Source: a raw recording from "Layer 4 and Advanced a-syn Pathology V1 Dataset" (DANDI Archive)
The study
Alpha-synuclein preformed fibrils, which seed Lewy-like aggregates, were injected into mouse primary visual cortex (V1). Neuronal calcium was then imaged in vivo: layer 4 in Scnn1a-Cre:GCaMP8s mice 3-6 months after injection, and advanced pathology in Thy1-jRGECO1a mice at 11-13 months.

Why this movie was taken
It is one of many runs collected to follow V1 activity after injection; nobody chose it for what it shows. It is a spontaneous activity run in a live Scnn1a-Cre:GCaMP8s mouse at 4 months; the file does not say whether this mouse received fibrils or was a control. Two-photon imaging at 10 Hz of GCaMP8s, targeted mainly to layer 4 excitatory neurons; it brightens when they fire and does not label aggregates. Left: fluorescence, fixed contrast. Right: same field, dF/F above each pixel's 30th percentile in this clip, 0% (black) to +102% (white); fine speckle is noise, embossed edges are tissue motion. The clip covers 59.6 s (raw frames 1874-2473 of 3000) in 150 frames, four raw frames averaged in each (0.4 s), so fast events are blurred. Frames were rigidly aligned and smoothed; bleaching was not corrected. Scale and this run's depth are not recorded; the view may be rotated or mirrored.

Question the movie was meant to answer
What spontaneous calcium activity, if any, do the labelled V1 neurons show, and how is it distributed across cells and time?

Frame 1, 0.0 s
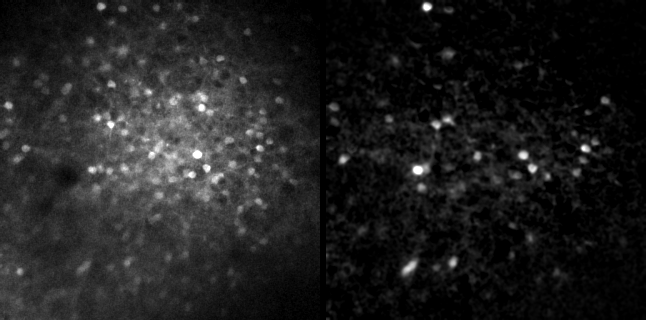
The field is a living sheet of V1 cortex in which excitatory neurons, mainly layer 4 cells, carry GCaMP8s. These neurons normally receive visual input from the thalamus and excite one another and the layers above, while unlabelled inhibitory cells restrain them. When a neuron spikes, voltage-gated channels admit calcium, GCaMP8s binds it and brightens, and pumps and buffers then clear it. The run asks which cells fire without a designed stimulus, and whether they do so alone or together. Alpha-synuclein aggregates could disturb that balance, but this animal's treatment is unknown and aggregates are not labelled.

At this moment activity is sparse and scattered. Dozens of compact somata are visible within a diffuse glow, probably from dendrites, axons and out-of-focus cells, yet only about twenty stand clearly above their own low level in dF/F. Active cells sit beside silent neighbours, and the neuropil is only weakly raised, arguing against a field-wide burst. One active soma appears to extend a thin process, perhaps a calcium-filled dendrite. Resting brightness is a poor guide to firing: one very bright central soma barely registers in dF/F, probably reflecting high expression or steady calcium, whereas a modest one near the dark, probably vascular, gap is among the strongest. One frame cannot show whether these signals are rising or decaying.

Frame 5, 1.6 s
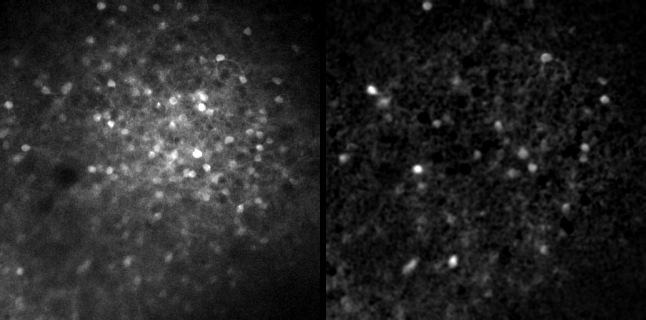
Diffuse neuropil signal swells across the whole field while most of the cells active at the start calm and a different few begin to fire. The glow rises by roughly 7-11% between 0.8 and 1.6 s in the centre and every corner, which suggests dendrites and axons sharing a brief wave of input that few somata join. The adjacent pair of somata left of the bright centre meanwhile loses signal, its thin process fading early, and the topmost soma and the elongated lower cell also dim. Calcium clearance is outpacing entry in these cells, so the first frame probably caught the tail of earlier firing. The soma near the presumed vessel stays strong throughout, more consistent with repeated spiking than with one brief event.

A soma at upper left jumps in the last 0.4 s, just after its neighbour began to brighten. This could reflect shared input or coincidence, since a single pairing cannot establish coupling. A soma at upper right brightens along with a curved process, possibly calcium spreading into a dendrite, though slight focal wobble could also bring a process into view. The dark cell-sized spots are mostly brightly labelled somata lying below their own baseline, including a left-central cell that is still dimming, so they mark quiet cells within the raised glow rather than a focus shift.

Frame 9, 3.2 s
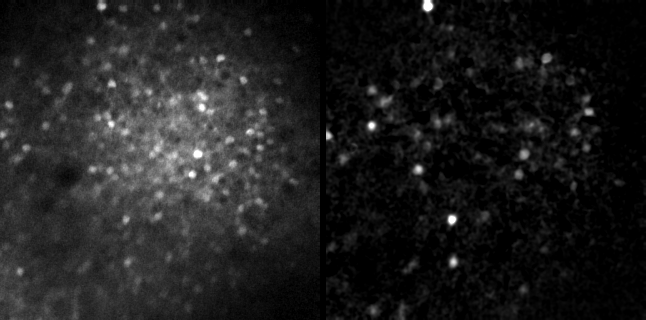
Individual neurons take turns firing as the field-wide neuropil swell passes, and it leaves no common somatic burst behind. The glow holds to 2.0 s and then subsides. A soma below the central cluster, only weakly raised at 1.6 s, turns on by 2.0 s, then stays near the display ceiling to 3.2 s. A fast rise with a sustained plateau suggests a spike burst or continued firing, although clipping hides further changes. Its neighbour below was already active, so the two overlap but did not start together. Another soma at left jumps at 2.8 s, and the topmost soma, which had been fading, climbs sharply from 2.8 s, showing renewed firing.

Meanwhile, the upper-left soma that jumped at 1.6 s loses over half its signal in about a second, as expected when spiking slows and calcium is cleared. The presumed perivascular soma weakens but persists.

The upper-right soma and its curved process both fade by 2.4 s. The soma is bright again by 3.2 s without the process, so a second firing episode or a small focal shift could explain the difference.

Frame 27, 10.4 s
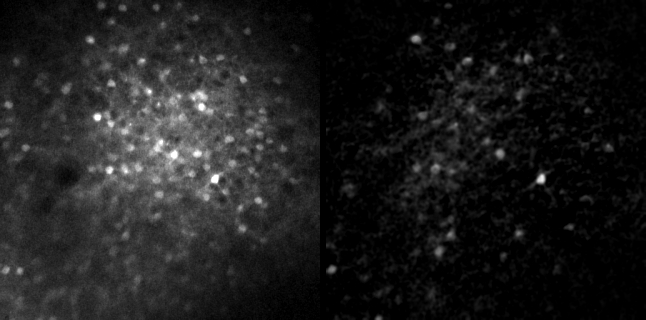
The network passes through a lull, and firing then moves almost entirely to other neurons. From 3.6 to 5.6 s the neuropil glow drops across the whole field, below its level at the start, and fewer than ten somata stay clearly raised. Shared synaptic drive has probably fallen away. The topmost soma and the one below the central cluster still hold near ceiling through 4.4 s. By 5.6 s the topmost has lost most of its signal and the other over a third, so calcium clearance wins once their firing slows. One left-central soma peaks around 4.4-4.8 s and another, just beside it, at 5.6 s, so individual cells can fire during the lull.

The glow partly returns from 6.0 s. A soma in the central-right cluster stays raised from 6.8 to 9.2 s, suggesting sustained firing.

By 10.4 s the strongest cell is a lower-right soma, only modestly raised earlier, that now shows short processes tapering away from it. These are probably proximal dendrites, with calcium admitted as spikes propagate back into them, although a focal shift could contribute. A weak diffuse rise also spreads across the dense centre. It could be shared neuropil input, but embossed texture at 6.8 s shows that motion can add to such signals.

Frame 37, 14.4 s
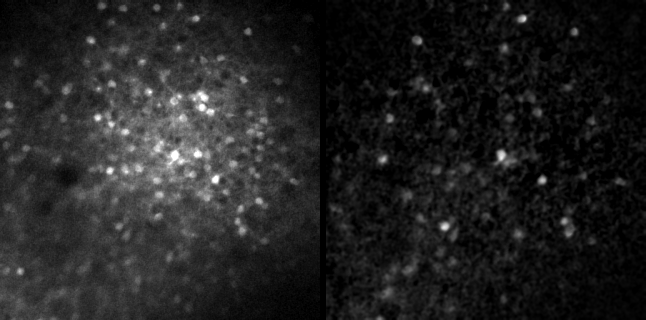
Several neurons begin firing close together, though this still falls short of a field-wide burst. Between 10.4 and 11.2 s, a left-central soma, a lower-left soma and a lower-right pair all brighten as the strong lower-right cell approaches ceiling. The central glow rises with them, stays raised to 11.6 s and fades by 12.4 s. That overlap hints at brief shared input. The pattern of cells stays steady through it, and the dark cell-sized spot near the centre is the very bright soma sitting at or below its own baseline, silent while others fire.

The strong lower-right soma then dims sharply by 12.4 s, while one of the pair below it peaks. A thin process between them persists faintly, so it could be a dendrite of either cell; it does not show that one drives the other.

The lower-left soma dips near 12.8 s, climbs back almost to ceiling at 13.6-14.0 s and is still bright at 14.4 s, so it has fired again rather than decaying from one burst. A soma near the upper edge jumps to ceiling between 11.6 and 12.4 s and holds to about 14.0 s, and a central soma strengthens last. Handover between individual cells therefore continues.

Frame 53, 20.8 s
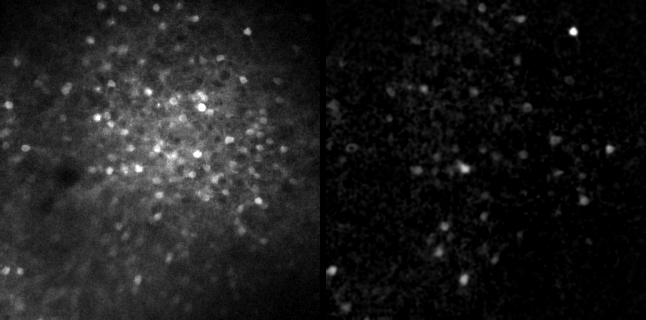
Neuropil signal swells across most of the field at 14.8-15.2 s, and about thirty somata are raised together, the largest co-active set so far. The glow is strongest toward the lower left, and two upper-left somata jump from near baseline to or near ceiling within 0.8 s, with a third joining at 15.6 s. Shared synaptic drive would fit, and a slight shift of the tissue may add to it. Most labelled cells still stay quiet, so this is partial recruitment rather than a population burst.

The bright central soma fades between 14.4 and 15.6 s. A lower-right soma brightens by 15.6 s, then dims as its neighbour, the same strong cell that fired near 11 s, returns close to ceiling at 16.0-16.4 s; both are weak by 17.6 s. Embossed texture at 15.6 s marks motion, so the process trailing from the first soma may partly reflect it.

The upper-edge soma is back near ceiling from 16.0 to 18.4 s, a second firing episode rather than one long decay. A left-central soma builds to ceiling at 18.0-18.8 s and remains raised at 20.8 s, probably through repeated firing. The lower-left soma also partly recovers after fading.

At 20.4 s an upper-right soma jumps to ceiling, and two lower cells brighten. The glow is low by 20.8 s, so these cells keep high signal without a visible field-wide neuropil rise.

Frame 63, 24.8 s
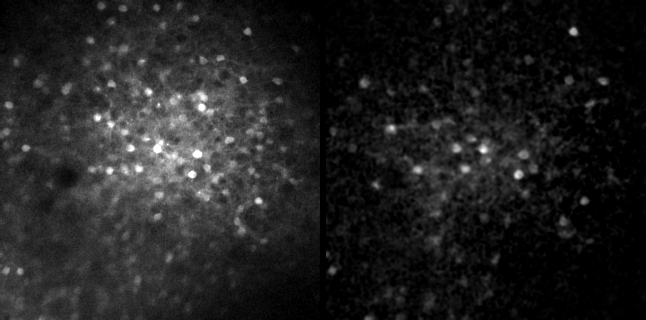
Several central neurons switch on almost together between 24.0 and 24.8 s, the most compact local group event so far. At least five somata in and around the dense centre rise clearly from near baseline, two of them also becoming conspicuously brighter in raw fluorescence, so firing is a better explanation than motion for those cells. The surrounding neuropil glow rises with them while the pattern of cells stays sharp and in register, which favours shared synaptic drive over a focus shift, though out-of-focus cells could add to it. Many neighbours stay quiet, so recruitment is partial.

Before this, activity was sustained in only a few cells. The left-central soma stayed active throughout, probably by repeated firing, while the soma beside the presumed vessel, strong in the opening seconds, fired again and peaked around 23.6-24.0 s; the perivascular one weakens slightly as the group appears. A lower-right soma peaks at the same time, then fades. The upper-right soma falls from ceiling to about two thirds by 21.2 s, then dips and rebounds near 22.4 and 24.8 s, as renewed spiking would produce. A diffuse patch below the centre, strongest near 24.0 s, is brief and ambiguous.

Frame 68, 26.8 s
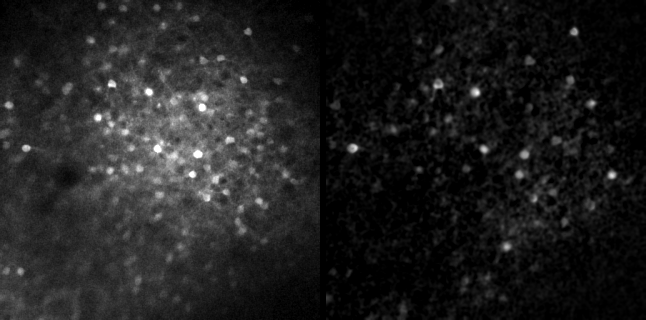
The central group event peaks with a field-wide neuropil swell at 25.2 s, then breaks up within about a second. Most of its somata and the surrounding glow fall between 25.2 and 26.0 s. One central soma climbs to ceiling around 25.6-26.0 s and is still raised at 26.8 s, and another, at the lower right of the group, dips and then peaks again at 26.0 s. A brief shared drive could have recruited them, with continued spiking in those two, but different calcium buffering could also contribute.

Other neurons join in sequence. A right-edge soma and one above it rise by 25.2 s, an upper-central soma nears ceiling by 25.6 s, and a central-right soma jumps at 26.0 s, then declines. A far-left soma brightens sharply by 26.8 s in raw fluorescence too, supporting real firing. These staggered onsets argue against one sustained population burst.

Thin processes appear beside several somata at 25.2-25.6 s. The tissue is well registered in these frames, so calcium-filled dendrites are plausible, although some have no clear active parent soma; embossed texture at 26.4 s shows motion only later.

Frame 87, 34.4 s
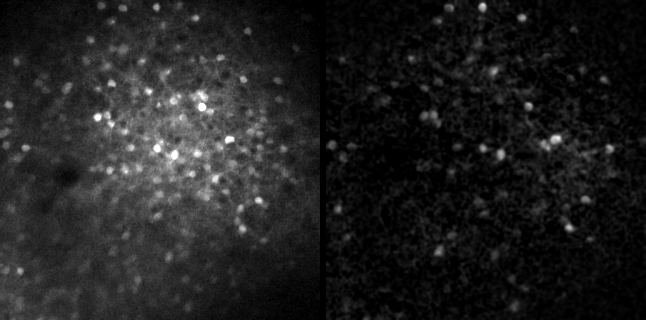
A small neighbourhood of neurons fires together from 27.2 to 28.0 s, in a more compact group than at 24.8 s. The strong lower-right soma of the earlier bouts near 11 and 16 s jumps from near baseline to almost ceiling at 27.2 s, also brightening in raw fluorescence, with a short tapering process, probably a proximal dendrite. Several somata just below it rise over the same second, within a diffuse halo confined to that side of the field, which could be local dendrites and axons or out-of-focus light. The halo and most neighbours fade by 29.2 s, but the lead cell stays strong to 30.4 s and is weak by 32.0 s. Brief shared input with extra spiking in that cell would fit, though one event cannot show who drives whom.

Elsewhere the handover continues. The far-left soma decays by 29.2 s. A different top-edge soma from the one active in the opening seconds reaches ceiling by 28.8-29.2 s and stays raised to 34.4 s, and the upper-edge soma beside it fires again at 31.6-32.4 s. A left-central soma peaks at 29.6-30.4 s while its immediate neighbour is silent; that neighbour fires at 30.8 s and again near 33.2 s, so adjacent cells can fire separately. By 34.4 s a central-right pair has risen amid weak local glow, possibly another small group event.

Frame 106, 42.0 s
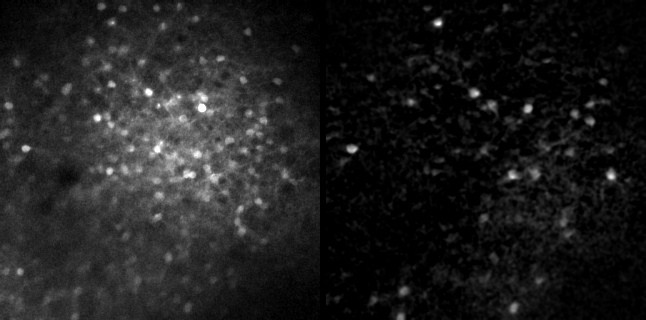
Activity falls back to a few cells, then returns in a scattered set, so the central-right pair did not begin a larger group event. That pair dims by 35.6 s and is near baseline by 36.8 s. The left-central soma that fired near 30 s jumps to ceiling again at 35.2 s, holds high through 36.8 s, then decays, probably a second spike burst followed by calcium clearance; its neighbour stays weak.

Neuropil signal rises across the field from 36.4 to 37.6 s with few strong somata, then at 38.4 s is concentrated around several right-sided cells, including one of the earlier pair. The cells stay sharp and in register, so shared synaptic drive that seldom reaches spiking in the labelled cells is a better fit than defocus. The glow is at its lowest of this interval at 39.2-39.6 s.

The very bright central soma, already moderately raised at 34.4 s, is strongest in two bouts near 39.2 and 41.2-41.6 s, with a dip between them. It therefore does fire, and its high resting signal need not mean constant calcium. By 42.0 s, far-left, upper-central and lower-central somata have brightened in raw fluorescence too, supporting real firing across separate sites. Fine texture shows motion, making the lower-right glow and the processes uncertain.

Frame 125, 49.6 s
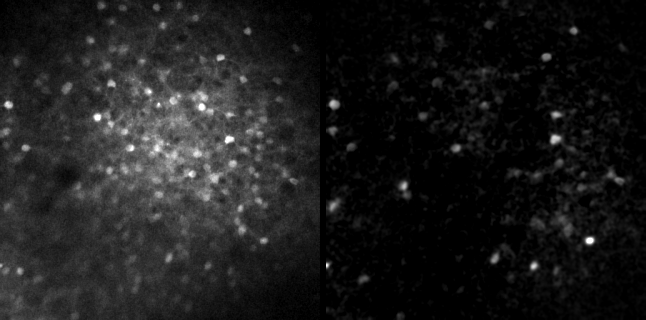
The scattered set first strengthens at 42.4 s, as neuropil signal rises across the field and the far-left soma reaches ceiling, and then disperses without becoming a population burst. The very bright central soma falls through 43.2 s and reaches baseline by 44.4 s, consistent with transient firing. By 44.0-44.4 s the glow has almost gone, among the lowest levels of the minute so far, yet the far-left and a left-central soma remain strong, so these cells can stay active without a visible rise in surrounding neuropil.

The far-left cell then fades while the left-central one, the same cell as near 30 and 35 s, plateaus near ceiling at 44.8-46.4 s and declines, probably as firing slows and calcium is cleared. At 44.8-45.2 s a patch of weakly active right-sided somata and neuropil brightens together, perhaps brief local drive. Two lower-right neurons take separate turns: one nears ceiling at 44.8-45.6 s, with a short process that is probably a proximal dendrite, and is weak by 47.2 s, while the other jumps to ceiling at 47.6 s and stays bright. A lower soma active at 43.2 s fades, then returns at 49.2 s, indicating a second firing episode.

By 49.6 s a central-right pair and another soma beside the presumed vessel, not the one active earlier, have also risen. Weak glow reappears around the centre and lower right, perhaps local synaptic activity, though defocus could contribute.

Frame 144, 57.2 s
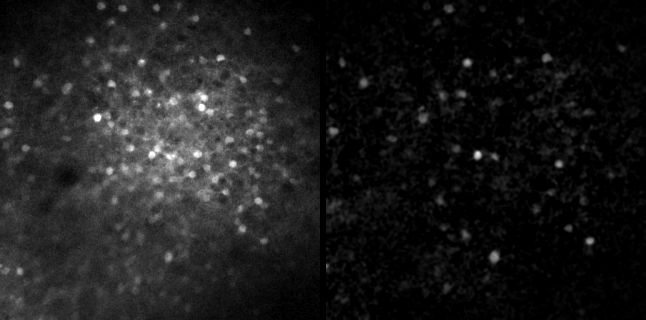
The neurons keep trading firing across the field, and the weak glow at 49.6 s does not grow into a population burst. The central-right pair and the soma beside the presumed vessel lose most of their signal by 50.8 s, whereas the strong lower-right soma dips at 52.0-52.4 s, recovers by 53.2 s and remains high to 56.0 s. Clearance after one event would not produce that recovery, so renewed firing is likely.

Upper-left and upper-central somata fire together from 50.8 s, reach ceiling by 51.2-51.6 s, then drop by 53.6 s. As the upper-central one turns on, a long tapering process lights up from it and fades within about a second while the soma stays bright, probably a dendrite filled briefly by back-propagating spikes. At 52.0-52.4 s a beaded line brightens at lower right, perhaps another dendrite or a row of small somata.

A central-right soma rises at 53.6 s, stays at ceiling from 54.0 to 55.6 s, brightening in raw fluorescence too, and is much weaker by 57.2 s. Another upper-central cell follows about 0.8 s later, joined at 54.8 s by weak somata and broad diffuse signal. Shared input could link them, but motion or defocus could contribute to the glow.

By 57.2 s those cells are fading while a central soma, moderately raised at 56.0 s, becomes the strongest and a lower soma rises.

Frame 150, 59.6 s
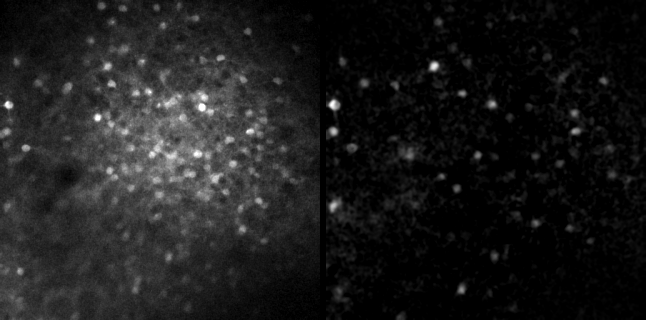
A local group of upper-central neurons fires in a staggered order, then activity passes elsewhere. One soma leads at 57.6 s. Two neighbours climb by 58.0 s, the farther one also brightening in raw fluorescence. That last cell is weak by 59.2 s, while the middle one stays raised, probably through extra spiking. A diffuse rise nearby at 57.6-58.0 s would fit shared synaptic drive, and its streaks could be dendrites, though a small focus shift cannot be excluded.

The earlier central soma fades, and the lower soma peaks at 57.6 s before it too declines as calcium is cleared. A right-sided soma peaks at 58.8 s, three far-left cells are high by 58.8-59.2 s, and an upper-left soma jumps last, at 59.6 s, even as the diffuse glow falls.

Over this minute, V1 neurons therefore fire sparsely and mostly asynchronously, with brief, partial local coincidences and no field-wide burst of somata. Their surrounding neuropil is more collective: it swelled across much of the field near 1.6, 14.8, 25.2, 36.8 and 42.4 s and fell to lulls near 5 and 44 s. Without treatment identity or a control, this pattern cannot be attributed to alpha-synuclein.

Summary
Excitatory V1 neurons, mainly in layer 4, normally combine thalamic and recurrent excitation while inhibitory cells limit its spread. Spikes admit calcium, GCaMP8s brightens, and clearance restores baseline.

Over 59.6 s, activity passed among scattered cells. About twenty somata were raised at 0.0 s, and most of the strongest had faded by 3.2 s as others fired. Some cells held high signal for seconds, such as the soma below the central cluster (2.0-4.4 s), which suggests repeated spiking. Others fired in several bouts: one lower-right soma near 11, 16 and 28 s, one left-central soma near 30, 35 and 45 s.

The surrounding neuropil behaved more collectively. Its glow swelled by up to about 10% over much of the field near 1.6, 14.8, 25.2, 36.8 and 42.4 s and sank to lulls at 4.4-5.6 and 44.0-44.4 s. More somata were active when it was high, most at 14.8 s, with about thirty. Several central neurons rose together at 24.0-24.8 s and parted by 26.0 s. A smaller neighbourhood fired at 27.2-28.0 s, mostly fading by 29.2 s. A weak right-sided patch at 44.8-45.2 s and a staggered upper-central group at 57.6-58.0 s followed.

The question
The movie answers this partly. Labelled neurons clearly show spontaneous activity that is sparse, spread across the field and mostly asynchronous: after local neuropil is subtracted, pairs of somata are almost uncorrelated on average (0.02). The active sets differ between 0.0, 10.4, 42.0 and 59.6 s, although some cells recur. Neuropil fluctuations are shared even between distant parts of the field (correlation about 0.3), but no field-wide burst of somata appears. A spontaneous run from another mouse in the dataset shows stronger coordination (0.23), so such coordination would have been detectable here.

Spike counts, exact order and coupling remain unresolved because averaging blurs fast events, the display clips, motion adds false signal, and a within-clip baseline hides steady firing. Layer is uncertain because depth is not recorded. With treatment unknown and no control, nothing here can be attributed to alpha-synuclein.

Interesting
1. Neuropil swelled together while few somata joined. Shared synaptic input that seldom drives spiking could explain this; in other work on mouse V1, neuropil was coherent over at least 200 micrometres and far more correlated than cell pairs [PMC5519560]. Confidence is moderate to high for the shared glow, whose 25.2 and 36.8 s peaks came without visible loss of focus, and low for its cause. Small local coincidences are weaker evidence: the groups at 24.0-24.8 and 44.8-45.2 s only reach or slightly exceed the chance level, and the others do not. Test: the whole run with motion correction, alongside running and pupil records.

2. Adjacent neurons often fired separately. One left-central soma was at ceiling at 29.6-30.0 s while its neighbour was silent, and the neighbour fired at 30.8 and 33.2 s. Nearby cells may receive different inputs or inhibition, although the closest pairs were slightly more correlated (0.09) than distant ones (0.01). Confidence is high for the separate timing and low for the mechanism. Test: correlation against distance over the full run, then visual tuning of the same cells.

3. Resting brightness did not predict activity. One persistently bright soma, at the upper side of the dense centre, was barely raised at 0.0 s and silent near 11-14 s, yet active in bouts near 34, 39 and 41.6 s and back at baseline by 44.4 s. High expression or elevated resting calcium could explain this. Confidence is moderate for the dissociation and low for either cause. Test: a calcium-insensitive co-expressed reference or lifetime calcium imaging, repeated over weeks, with later aggregate staining of the matched cell.

